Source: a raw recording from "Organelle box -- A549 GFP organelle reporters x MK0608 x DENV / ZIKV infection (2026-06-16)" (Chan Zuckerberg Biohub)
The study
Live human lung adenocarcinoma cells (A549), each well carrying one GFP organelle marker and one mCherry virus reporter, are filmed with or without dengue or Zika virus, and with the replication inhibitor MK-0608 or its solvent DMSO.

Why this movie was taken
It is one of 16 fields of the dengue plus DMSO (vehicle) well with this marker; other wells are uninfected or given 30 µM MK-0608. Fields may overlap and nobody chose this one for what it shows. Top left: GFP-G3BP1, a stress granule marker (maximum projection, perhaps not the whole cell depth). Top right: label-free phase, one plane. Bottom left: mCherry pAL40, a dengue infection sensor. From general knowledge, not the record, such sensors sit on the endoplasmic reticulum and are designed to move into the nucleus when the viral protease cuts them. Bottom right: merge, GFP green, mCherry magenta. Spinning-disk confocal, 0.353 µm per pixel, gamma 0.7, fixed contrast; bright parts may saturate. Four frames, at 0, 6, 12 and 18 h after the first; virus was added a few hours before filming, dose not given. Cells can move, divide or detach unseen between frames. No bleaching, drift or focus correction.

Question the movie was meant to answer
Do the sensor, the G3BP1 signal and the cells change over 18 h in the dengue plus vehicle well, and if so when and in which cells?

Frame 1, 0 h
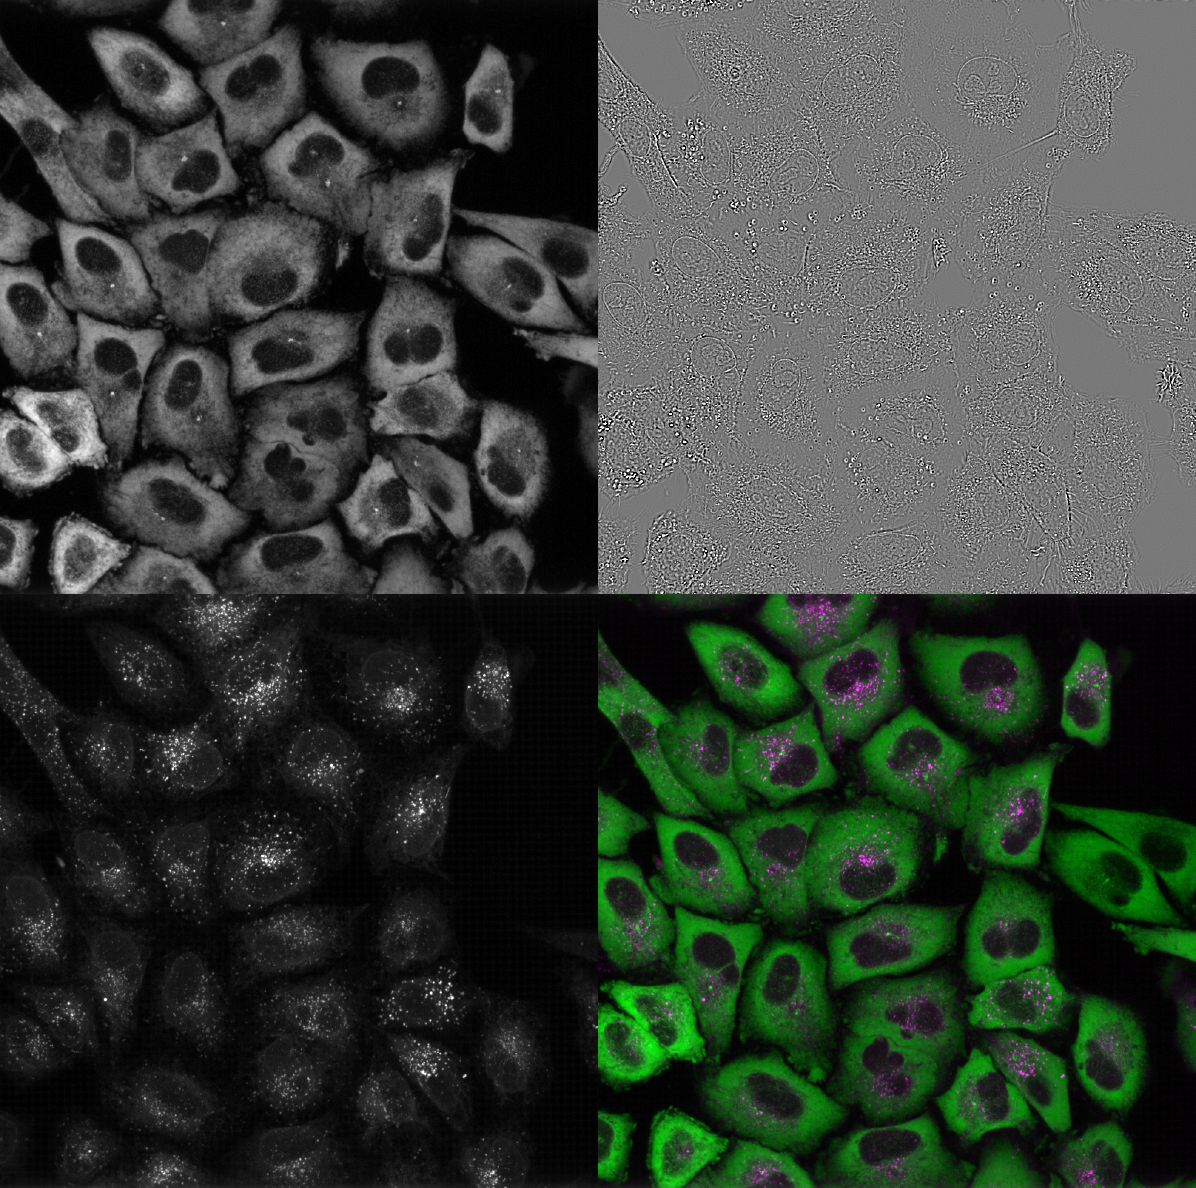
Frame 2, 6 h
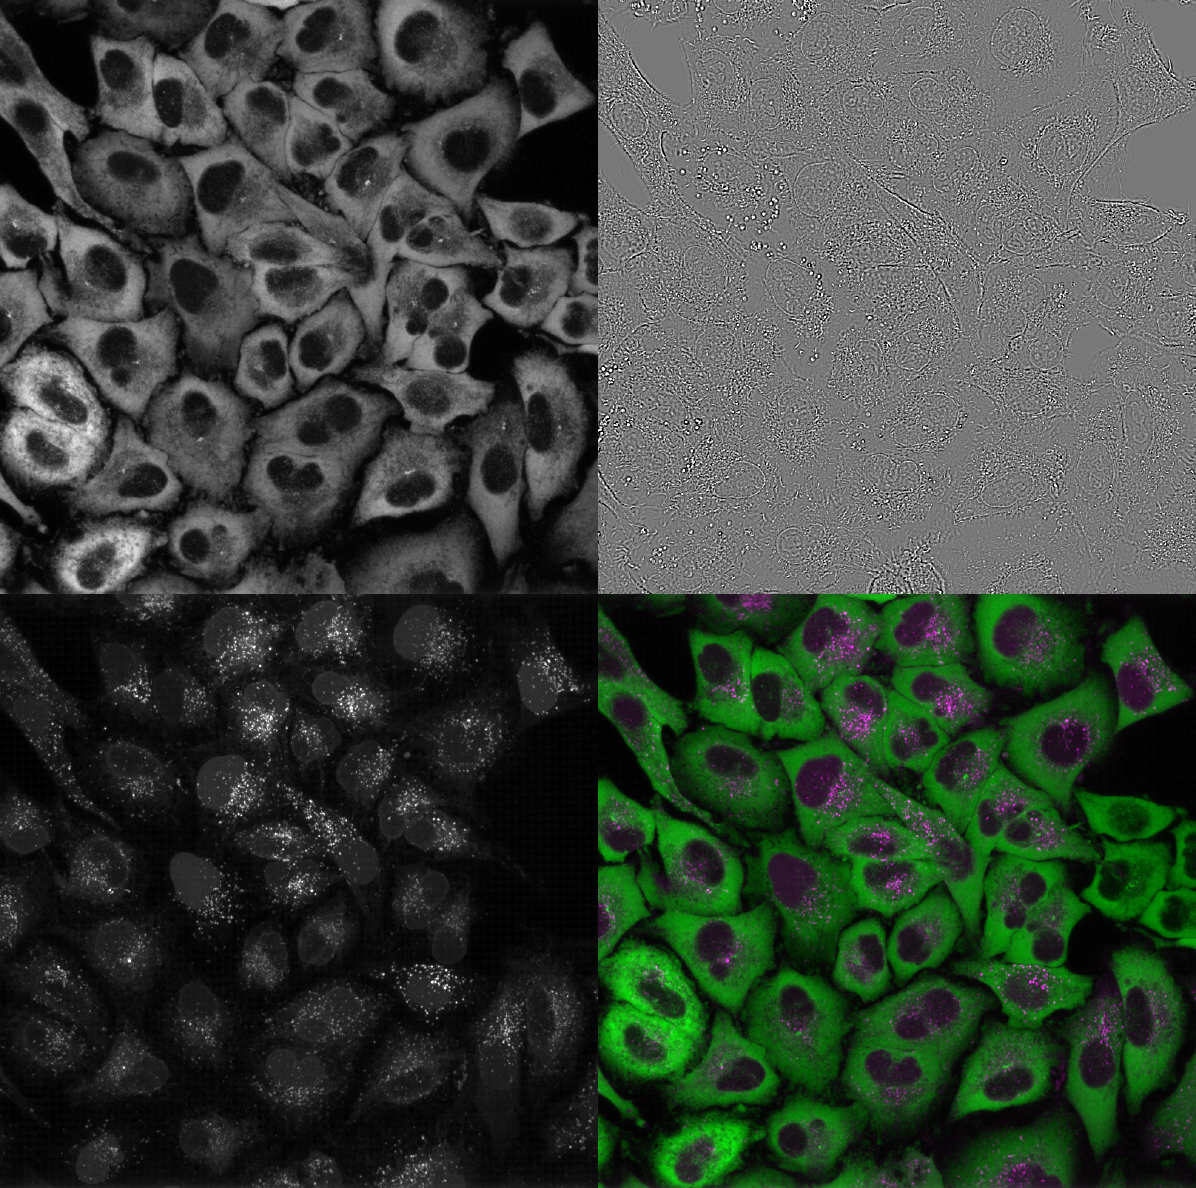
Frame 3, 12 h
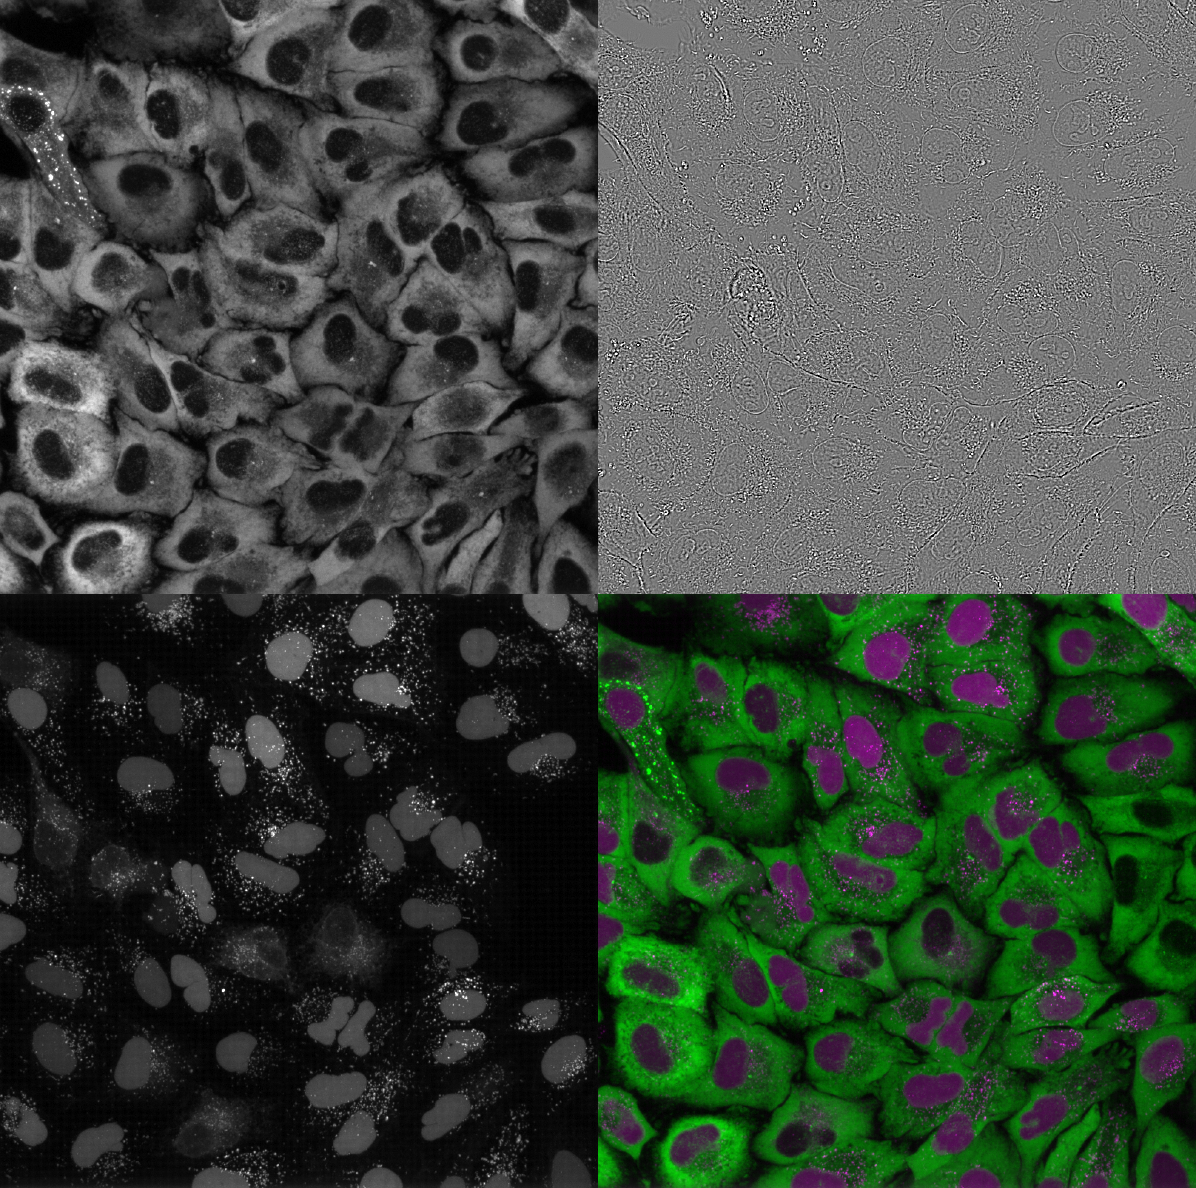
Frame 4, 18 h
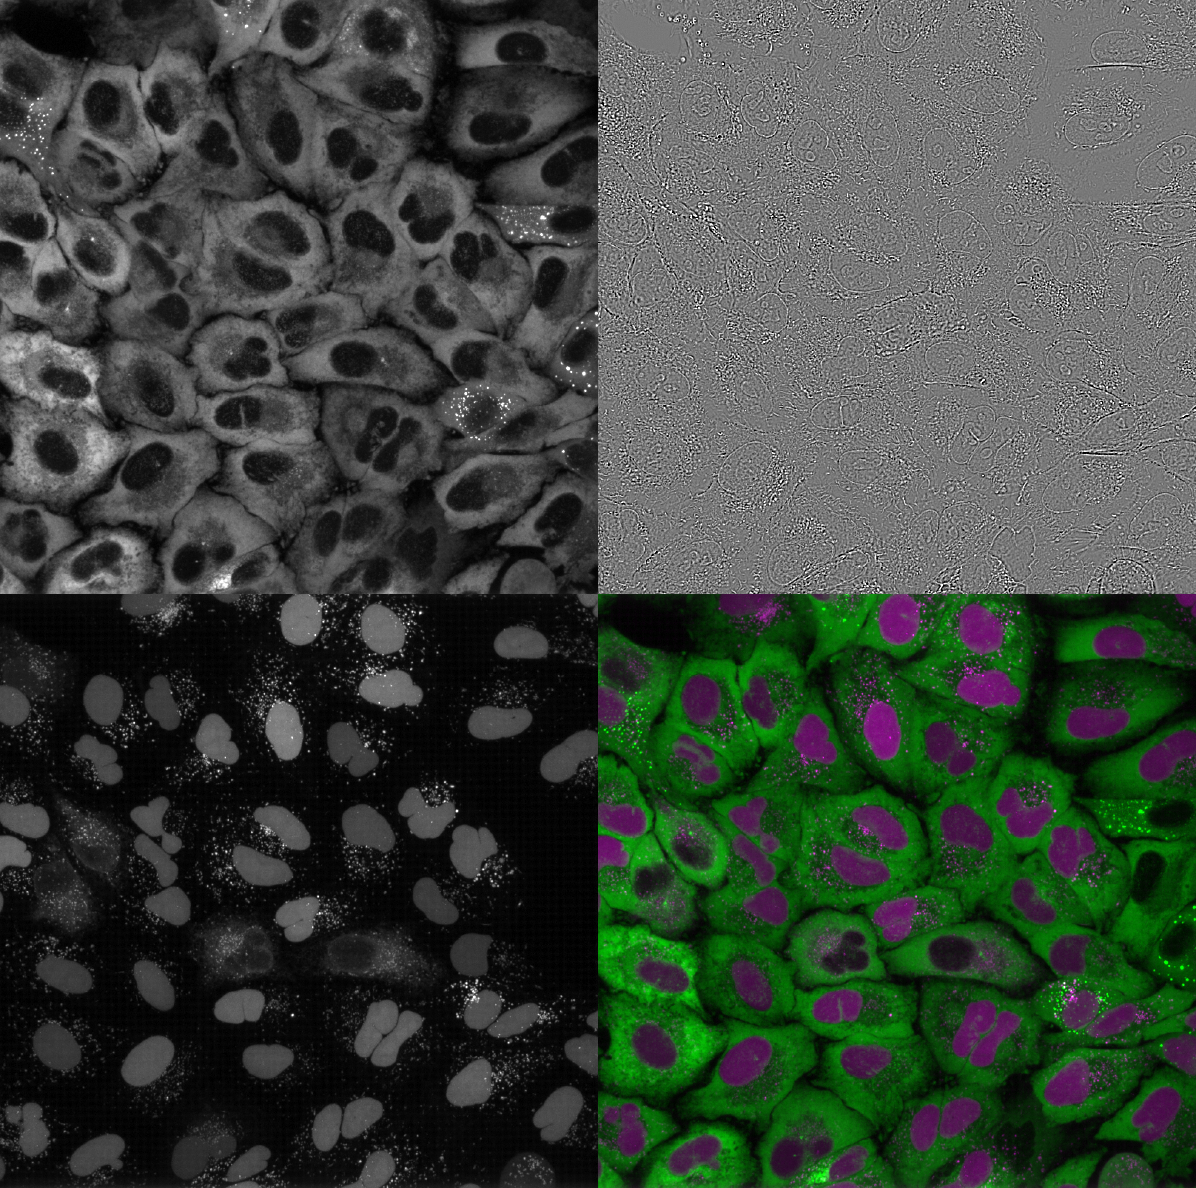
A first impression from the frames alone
Granule-forming cells may be early sensor converters, with G3BP1 condensing hours after cleavage. The left-edge cell's nucleus is already partly filled at 6 h, and its G3BP1 has condensed by 12 h. The low-right cell granular at 18 h lies where a cell with unusually dense sensor puncta sits from 0 h, which seems to have a filled nucleus by 6 h and diffuse G3BP1 at 12 h. If this is one cell, condensation comes 6 h or more after detectable protease activity in both. Inference: granules may need a long or high viral load, such as dsRNA escaping replication membranes, with the earliest infected cells crossing the threshold first. Many other cells filled by 6 h stay diffuse, so early conversion is not sufficient, and two cells cannot establish a rule.

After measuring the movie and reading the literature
G3BP1 granules appear late, not only in early converters
In dengue-infected lung cells of one well, all nine granule-forming cells that could be followed had a switched infection sensor when granular, but they were not clearly the earliest to switch, and about a fifth of granule clusters at 18 h lay where no sensor was detectable.

Two tests the claim needs are missing. Cleavage could not be normalised to each cell's own plateau, and 6 h spacing cannot resolve onset order. The one expression-independent test I could run came out null.

The sensor is perinuclear at 0 h and fills most sensor-positive nuclei by 12 h. G3BP1 stays diffuse through 6 h; one cell is granular at 12 h and four clusters are seen at 18 h.

Both named cells are real. The left-edge cell's nuclear/cytoplasmic ratio goes 0.72, 1.59, 11.9 as granules appear; the low-right cell goes 0.89, 3.2, 12.8, 15.6 with 0, 0, 0, 33 GFP spots, identity probable. A lag above 6 h holds for one of the two; the left-edge lag is only bounded below 12 h. At 6 h the left-edge cell ranks 0.32 of 38 by ratio: ordinary, not early.

In four fields of one well I followed nine sensor-positive granular cells. Nine of nine had filled nuclei when granular, though most nuclei are filled by then. Six of nine appear converted in an earlier, granule-free frame, two marginally, one not. The seven granular at 12 h were not earlier by ratio (mean rank 0.58, p=0.24; without two weak cells 0.49, p=0.54). They were higher by absolute nuclear sensor (0.785, p=0.003-0.004; without weak cells p=0.011-0.047), a measure mixed with expression. The ratio is itself imprecise: visibly unfilled late nuclei read 1.9-6.8. A modest association thus remains possible. Five of 22 clusters at 18 h lie where no filled sensor nucleus is near, so these cannot be timed.

One uninfected field gave one cluster, at a dying cell; one MK-0608 field gave one, with conversion delayed. One field each cannot prove that infection causes granules.

Could processing produce this? GFP is a maximum projection, so spots of an overlying neighbour can be assigned to the wrong cell, and granules outside the projected depth are missed; contrast and gamma are fixed and saturation is negligible. Projection would not create round spots in whole cells only from 12 h. Bleed-through is unlikely.

Nearest known: in A549, DENV4 raises phospho-eIF2α only after 12 h, through PKR (PMC10653888); similar sensors move from about 8 h (PMC9640912). Late, minority granules are thus unsurprising; only the same-cell pairing is new. Seen: the timing and counts. Untested: cause, dsRNA escape, PKR, and whether these are stress granules or RNase L bodies.

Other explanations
1. First reader's reading (earliest-infected cells cross a load threshold first): about 0.28. For: 3 of 4 C_3_5 precursors rank 0.79-0.89 by ratio; absolute nuclear signal p=0.003-0.004, still p=0.011-0.047 without the weak cells. Against: left-edge cell rank 0.32, C_3_5 cell 9 rank 0.32, C_3_10 cell 0.00 by ratio; ratio test p=0.24.
2. High sensor expression, not early infection, goes with granules: about 0.12. For: absolute level is associated, ratio is not; C_3_10 and C_3_9 cells are among the brightest in puncta. Against: 5 of 22 clusters at 18 h are sensor-negative, so sensor is not required.
3. RNase L bodies rather than stress granules: identity, compatible with all timing readings; round small spots fit, no marker here separates them.
4. Bleed-through or projection artefact: below 0.05 (see report).
5. Mistracking: possible for the low-right and C_3_5 cell 6, unlikely for the left-edge and binucleate cells.

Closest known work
Nearest: PMC10653888 (opened, passages). In A549 infected with DENV4 or ZIKV, eIF2α phosphorylation comes after 12 h, peaks at 24 h, depends on PKR, and is called surprisingly late because infectious virus is already released by 12 h. Same cell line, same order (replication before stress signalling); populations at fixed times, and no G3BP1 tracking in the passages read.
PMC9640912 (opened): ER-anchored NLS reporter cut by the dengue protease, single-cell time-lapse, translocation from about 8 h, half maximum about 14 h. Same sensor principle; paired with an ER marker, not G3BP1.
PMC5225315 (opened): no stress granules detected in dengue-infected Huh7; cites the group's earlier few, sporadically oscillating granules (Ruggieri 2012, not opened).
PMC6613768 (opened): about 10% of Zika-infected cells have granule foci; introduction says dengue-infected cells lack them. Fixed cells.
PMC7008361 (opened): in A549 given poly(I:C), RNase L gives small G3BP1 bodies distinct from stress granules. Identity only; not dengue.
PMC8857493 (not opened, abstract only): flaviviruses recruit VCP to disassemble granules.
Left as new: only the pairing of a protease sensor with live G3BP1 in the same cells, 9 tracked cells at 6 h spacing, without a clear timing rule.

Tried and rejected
Automatic nuclear segmentation was unreliable at 0/6 h and its counts were not used. Nuclei at 6 h were chosen by eye from dark-blob candidates, 124 in four fields; tracks were drawn by eye, not blinded to the outcome. A binary 'converted at 6 h' cut marked half or more of cells, some visibly unfilled, and was dropped. The first impression that all four C_3_5 precursors were the field's earliest converters weakened once ranked. Do granules precede cleavage? Ten unconverted sensor-positive nuclei in the main field (five each at 12 and 18 h, some the same cells) had 0-2 GFP spots nearby, except one with 6 that adjoins the granular left-edge cell; with so few unconverted cells this cannot settle order. The automatic ratio itself reads 1.9-6.8 in those visibly unfilled nuclei at 12-18 h, because the annulus is dim, so low ratios (below about 7) at late frames do not by themselves prove conversion; at 6 h too the ratio is imprecise. D_3_1 and other controls were not opened (limit of 5).

